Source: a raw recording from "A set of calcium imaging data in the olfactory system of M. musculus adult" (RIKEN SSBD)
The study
In vivo two-photon GCaMP imaging of the adult mouse olfactory system (sensory neuron cell bodies, their axon terminals in glomeruli, mitral/tufted cells), comparing activity during nasal airflow and during odors at several dilutions.

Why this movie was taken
It is one trial of an odor series, not chosen for what it shows. A living, tracheotomized mouse gets artificial sniffing (one cycle per 0.6 s, inferred) and ethyl hexanoate 1:100 (inferred from the file label) for 12 s. Odor times were not recorded; onset near 55 s is inferred from other trials, so offset would be near 67 s. GCaMP3 reports calcium in mitral/tufted cells, probably dendrites in glomeruli (inferred); no structure is labelled. Both panels show the same 449 x 24 µm strip, about 0.66 µm per displayed pixel. Top: fluorescence, fixed contrast, lightly smoothed. Bottom: dF/F against the 48-53 s mean, blurred 4 µm: black no change, red +30%, yellow +80%, white +150% or more, blue -25%, cyan -50%. 273 frames, each the mean of 3 scans, 0.102 s apart, cover 48.0-75.8 s of an 81 s recording. No motion or bleaching correction; detector offset not subtracted.

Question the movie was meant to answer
Does fluorescence in this strip change around the odor exposure or with the sniff cycle, and if so where and when?

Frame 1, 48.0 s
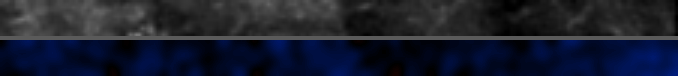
Mitral and tufted cells are resting here, before the inferred odor onset. These output neurons of the olfactory bulb each normally send a primary dendrite into one glomerulus, where it branches into a tuft and receives glutamate from sensory axons that express the same odorant receptor. Local inhibitory neurons shape that input. Depolarization and spiking let calcium enter the dendrites, and GCaMP3 reports it with a lag of a few tenths of a second, so fast firing is smoothed.

The strip is long enough to cross several glomeruli. Its diffuse, brighter patches are probably dendritic neuropil and the fine threads single dendrites, while the darker gaps could be periglomerular tissue, vessels or weakly labelled territory. Resting brightness reflects expression and focus as well as calcium, so it does not rank activity.

Calcium signal is now slightly below its 48-53 s mean along most of the strip, with small areas near or barely above it. Because that mean spans about eight sniffs, this shallow, widespread dip could be a low point in airflow-driven activity, but slow drift or slight tissue movement fits one frame equally well. Ethyl hexanoate will test which glomerular territories are excited, suppressed or left unchanged, and whether any sniff rhythm persists.

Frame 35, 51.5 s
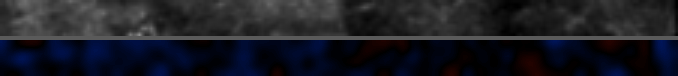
Mitral and tufted cells give no sustained calcium rise before the inferred odor onset, but their dendrites already follow the artificial sniffs. Between 48.0 and 51.5 s calcium signal swings up and down about once per 0.6 s along the whole strip, by roughly 6-8% from low to high in most territories and 12-15% in the dim far end. The dip at 48.0 s was one low of this cycle, and 51.5 s falls near another; the swing at the far end between 50.4 and 50.9 s is a low and the next high.

Airflow alone can drive this: in other work, respiration-locked activity arises largely from sensory neurons that respond to air pressure as well as odor [PMC8007577], and their axons would excite every glomerulus at the same phase. All territories do peak together here. Because even the dark gaps join in, a small focus shift at each air pulse could contribute; sideways movement at this rhythm is only about 0.1 µm, too little to explain it. The threads and patches keep their positions.

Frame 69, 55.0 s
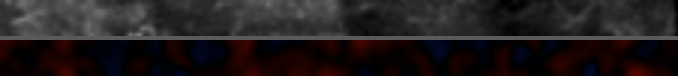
Mitral and tufted dendrites keep following the sniff cycle, and for two cycles they do so more strongly in one territory. This is the dimmer neuropil just beyond the sharp mid-strip edge, a stretch roughly 100 µm long, about the width of a mouse glomerulus. Its calcium peaks about 11-12% above the mean at 53.7 s and again at 54.3 s, with spots near 20%, and returns to the mean between the two peaks and after them. Its earlier peaks were mostly 3-6%. The far end peaks at the same moments by about 10%, as its ripple already did before, while the brighter neuropil across the edge stays near 5%.

These are therefore two enlarged sniff-locked transients rather than one lasting burst. Dendrites sharing a glomerulus receive common sensory input and excite one another, so slightly stronger airflow-driven or spontaneous input could lift them together. A small focus shift remains possible. The effect precedes the inferred onset and is gone by 55.0 s, so it is not evidence for an odor response.

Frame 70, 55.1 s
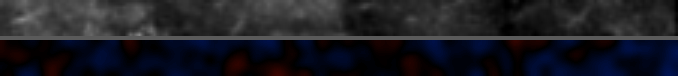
Mitral and tufted cells show no odor response yet; they are passing through the low point of a sniff cycle. Within one 0.1 s step, the signal slips from near its mean to slightly below it along most of the strip, most continuously in the far end, where the sniff ripple has been largest throughout. The lows before this one came at about 53.4, 54.0 and 54.5 s, so this dip arrives on schedule.

The step is only a few percent, a size and speed repeated in every cycle, so neither sudden suppression by local inhibitory neurons nor a change in excitation light is needed to explain it. Between airflow pulses, sensory drive would lapse and dendritic calcium would fall; a small focus shift with each pulse could add to it. The threads keep their positions.

Odor must also reach the epithelium and drive sensory neurons first, so little response is expected at this moment.

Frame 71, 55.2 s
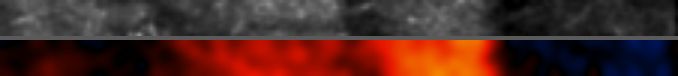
Mitral and tufted cells in at least two neighbouring territories now fire hard enough to load their dendrites with calcium, probably the first response to ethyl hexanoate. Within one 0.1 s step, the territory just beyond the mid-strip edge jumps from near its mean to roughly 40-50% above it, and the brighter neuropil across that edge rises about 20-25%. The near end barely changes, and the far end stays slightly below its mean, as it was before, so this shows no new suppression.

Odor carried in by one artificial inhalation would drive many sensory axons together, and the stronger rise may mark the glomerulus whose receptor is better activated. The rise starts one step after a low of the sniff cycle, and in three repeats of this trial it starts at the same cycle phase, as expected if inhaled air delivers the odor. The abrupt stop at the dark gap fits a glomerular border, and the unequal changes argue against a light-source fluctuation. GCaMP3 can rise this fast only with strong, synchronous firing. Earlier sniff-locked peaks in this territory reached only about 12%, so this jump stands well outside them.

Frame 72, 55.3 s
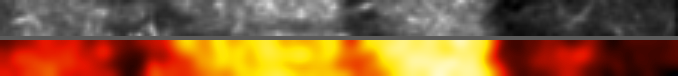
Mitral and tufted cells across most of the strip are now recruited, and the steep second step strengthens the reading of an ethyl hexanoate response. In the territory just beyond the mid-strip edge, dendritic calcium climbs from about 50-60% to well over 100% above its mean, and the brighter neuropil across the edge goes from about 30% to roughly 80%. The near-end dendrites, almost unchanged one step ago, reach about 30-40%, with their bright spots brightening in place. The far end turns from slightly negative to weakly positive.

This graded order probably reflects receptors that differ in sensitivity to the odor: strongly driven glomeruli cross threshold first, weaker ones later. Concentrated odors are known to recruit many glomeruli. Scattered light from active neighbours could explain part of the far-end rise. A dark patch near the near end barely changes, which argues against a global light change, though a focus shift is still not fully excluded.

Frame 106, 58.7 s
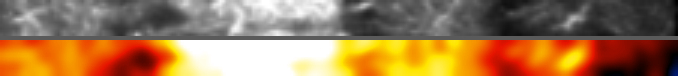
Mitral and tufted cells hold a strong response for more than 3 s, but neighbouring territories follow different time courses and different sniff phases. By 55.9 s dendritic calcium exceeds 150% above its mean on both sides of the mid-strip edge. The territory just beyond the edge then fades, mostly after 57.3 s, to about 60-70%, while the brighter neuropil across it stays mostly near or above 150%. Near-end dendrites ease only from about 75% to 67% when averaged over each sniff.

Every 0.6 s the near end, the oblique thread and the far end now swing by about 26%, 22% and 11-18% respectively. The far end's fall to its mean at 58.7 s is one low of this ripple; averaged over a cycle it stays near 20%. The territory beyond the edge peaks about 0.2 s away from the near end, a third of a cycle, and it also led the near end at onset by 0.1 s. Before odor they peaked together, so odor has probably split their timing; glomeruli and cells are known to differ in inhalation-linked latency [PMC6597857]. A common movement would move all of them together.

The odor has probably not ended, so sensory neuron adaptation, presynaptic inhibition or local inhibition could cause the selective fading. The oblique thread, probably a dendrite, rises more than its surroundings, so scattered light alone cannot explain it.

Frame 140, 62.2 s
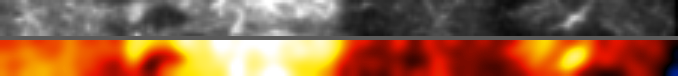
Mitral and tufted cells continue to separate by territory, although odor is probably still arriving. In the territory just beyond the mid-strip edge, dendritic calcium falls from about 60% to roughly 20% above its mean, mostly by 61.5 s. This is slower than GCaMP3 usually decays, so firing itself probably wanes through sensory adaptation or inhibition. The brighter neuropil across the edge sags only partly, to about 125%, and the spread between its sniff highs and lows becomes clear at about 20%. Its peaks coincide with those of its fading neighbour and come about 0.2 s before those of the near end, the oblique thread and the far end, so the glomerular groups keep separate places in the sniff cycle.

Meanwhile, a compact structure about 10 µm wide, beside the dark patch toward the near end, brightens from about 60.2 s and its core reaches roughly 85% by 62.3 s. It shows almost no sniff ripple. Its width fits a small soma, perhaps an external tufted cell, whose typical diameter is about 9 µm [PMC6096045], or a thick dendrite, recruited late or released from inhibition. A local focus change could also reveal it, but the same structure brightens several seconds into the odor in three repeats of the trial. The oblique thread and the far end hold steady averaged over each sniff, which argues against bleaching or a global light change.

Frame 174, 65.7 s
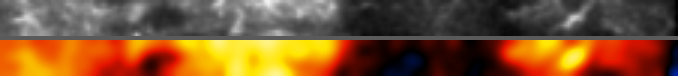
Mitral and tufted cells in the territory just beyond the mid-strip edge have now lost nearly all their excitation, although odor is probably still arriving. Dendritic calcium there falls from about 20% above its mean to 5-8%, mostly between 62.8 and 64.0 s, and one small spot drops slightly below its mean only at sniff lows. No sustained suppression is therefore evident.

The brighter neuropil across the edge also weakens, from about 125% to 95% averaged over each sniff, so adaptation or inhibition seems to reach it later and less completely. Its sniff ripple instead grows, to nearly 30% between high and low, as if each inhalation still delivers drive while the steady component wanes. In other work, adapting and suppressive responses of these cells closely matched changes in their glutamate input [PMC8059884], so reduced input is a plausible cause.

The compact structure near the dark patch dims to about 30% by 64.7 s, then climbs again to over 50% by 65.7 s, all in place. It waxes and wanes over seconds, far more slowly than the sniffs. The oblique thread, the near end and the far end decline little or not at all averaged over each sniff. Common sensory adaptation therefore cannot explain everything; circuit or receptor differences probably contribute.

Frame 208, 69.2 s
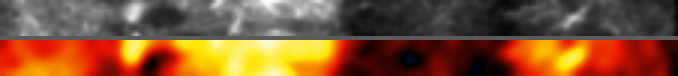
Mitral and tufted cells in the bright mid-strip neuropil give what is probably an off-response to odor withdrawal. Until 66.9 s their calcium rides the sniffs, between about 75% and 105-110% above its mean. At 67.2-67.4 s, 12 s after the response began, the expected fall does not come: calcium climbs on to nearly 120% by 67.7 s, with the core near 135%, then eases below 100%. Three repeats of this trial show the same surge about 12 s after onset, so a chance burst or focus shift is unlikely. Other work found juxtaglomerular cells that fire at odor offset [PMC3578271]; withdrawal may release these dendrites from inhibition.

The sniff ripple shrinks at the same moment, from about 30% to 8% in the bright neuropil and less elsewhere, as expected if each inhalation stops carrying odor. The far end keeps most of its ripple, so airflow itself probably continues. Near-end dendrites fall from about 45% to 35-38%. The territory just beyond the edge stays near its mean, so any release is selective.

The core of the compact structure beside the dark patch recovers to about 80% by 66.9 s and 90% by 69 s. Two seconds past inferred offset, such sustained signals suggest continued firing, perhaps from residual odor, rather than slow GCaMP3 decay alone.

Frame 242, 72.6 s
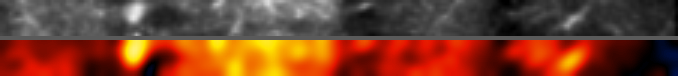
Mitral and tufted cells in the territory just beyond the mid-strip edge become active again about 4-5 s after inferred odor offset, while most other responses wane. Their calcium stays within a few percent of its mean until about 70.4 s. Sniff-locked peaks then grow, to about 14% at first, 20% by 71.9 s and 26% by 72.5 s, while the lows between them remain near the mean until the end of the interval. The dendrites are thus regaining their response to each inhalation, which fits recovery from sensory adaptation or release from inhibition and is hard to explain by slow focus drift. Three repeats of this trial show a similar late return, so a chance burst is unlikely.

Averaged over each sniff, the bright mid-strip neuropil declines to roughly 60%, the near end to about 30% and the oblique thread to just under 50%, consistent with fading odor drive. This decline over seconds is slower than GCaMP3 decay, so firing probably winds down gradually. The core of the compact structure holds near 95% with almost no sniff ripple, suggesting activity partly independent of its neighbours, or a signal near the indicator's ceiling. The far end eases as well, but its dip near the mean at 72.6 s is a sniff low.

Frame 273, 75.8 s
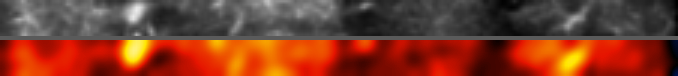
Mitral and tufted cells in the territory just beyond the mid-strip edge stay active 6-9 s after inferred odor offset, and respond strongly to each sniff. Their calcium peaks in successive cycles at about 38%, 48%, 40%, 39% and 32%, with lows of 13-23% between them; 75.8 s falls on the way down from one peak. Averaged over each sniff, the activity rises to about 34% near 73.7 s, then eases to about 25%. The ripple of nearly 20% exceeds the 7-12% seen before odor, so these dendrites now follow airflow, or residual odor, more strongly than at rest.

The bright mid-strip neuropil winds down further, from about 60% to just under 50%. The near end and the oblique thread hold roughly steady at about 30% and 50%; their apparent rises are sniff highs. Only the far end gains modestly, from about 11% to 19% per cycle average. Different territories therefore leave the odor response at different rates, which one fading odor source alone would not predict. The core of the compact structure holds near 95%.

The circuit has not returned to its pre-odor state. Residual odor, prolonged firing or altered inhibition could each keep it raised.

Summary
Mitral and tufted cells collect sensory-axon input in glomerular dendritic tufts, where local inhibition shapes their output; GCaMP3 reports the resulting calcium. Before odor, calcium along the whole strip rippled in step with the 0.6 s sniff, by about 6-8% (12-15% in the far end). From 55.2 s it rose steeply on both sides of the mid-strip edge, and from 55.3 s along most of the strip, exceeding 150% beside the edge by 55.9 s. The territories, probably glomeruli, then diverged in level and in sniff phase. The one just beyond the edge faded mostly after 57.3 s and was near its mean by 64 s, probably while odor continued. The bright mid-strip neuropil lasted longer, surged at 67.2-67.7 s as its ripple shrank, and declined to just under 50%. The faded territory regained sniff-locked activity from about 70.5 s, peaking at 48% near 73.7 s. Activity had not returned to baseline by 75.8 s. Adaptation and inhibition probably shaped these differences, but neither was measured.

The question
Yes, for both parts. Fluorescence changes abruptly at 55.2-55.3 s, at the same sniff phase as in three repeats of this trial, most strongly on both sides of the mid-strip edge and weakly in the far end. A second change, the mid-strip surge, comes 12 s later in this trial and its repeats, matching the inferred offset near 67 s. Attribution to ethyl hexanoate remains inference, because odor times were not recorded and no blank trial was available. Fluorescence also follows the sniff cycle throughout, with a period of 0.60 s. Before odor all territories peaked together, so airflow-driven activity cannot be fully separated from a small focus shift at each air pulse. During odor the ripple grew to 20-30% in the near end, the mid-strip neuropil and the oblique thread, and the mid-strip territories peaked about 0.2 s before the two ends. One common movement cannot explain that split.

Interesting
1. During odor, neighbouring territories locked to sniff phases about a third of a cycle apart, although they peaked together before it. Receptor sensitivity could set how soon each glomerulus fires after inhalation, or inhibition could delay some; phase might then carry odor identity. I am confident of the split, not its cause. Recording airflow while imaging sensory terminals and mitral/tufted dendrites together, across dilutions, would help separate these.

2. The territory just beyond the edge lost its excitation during odor while its neighbour stayed active, then regained sniff-locked activity seconds after inferred offset. Repeats show the same. Sensory adaptation and its recovery, or inhibition and its release, could explain it. I am confident of the sequence. Blocking GABA-B receptors locally, and varying odor duration with measured timing, would discriminate.

3. A compact structure about 10 µm wide, beside the dark patch, brightened from about 60.2 s, dimmed by 64.7 s, then recovered and stayed high, with almost no sniff ripple. It waxes and wanes in the repeats too, at different times, so simple focus drift is unlikely. It could be an external tufted cell recruited late; confidence in the activity is moderate, in its identity low. Volumetric imaging, a calcium-insensitive marker and cell filling would test this.

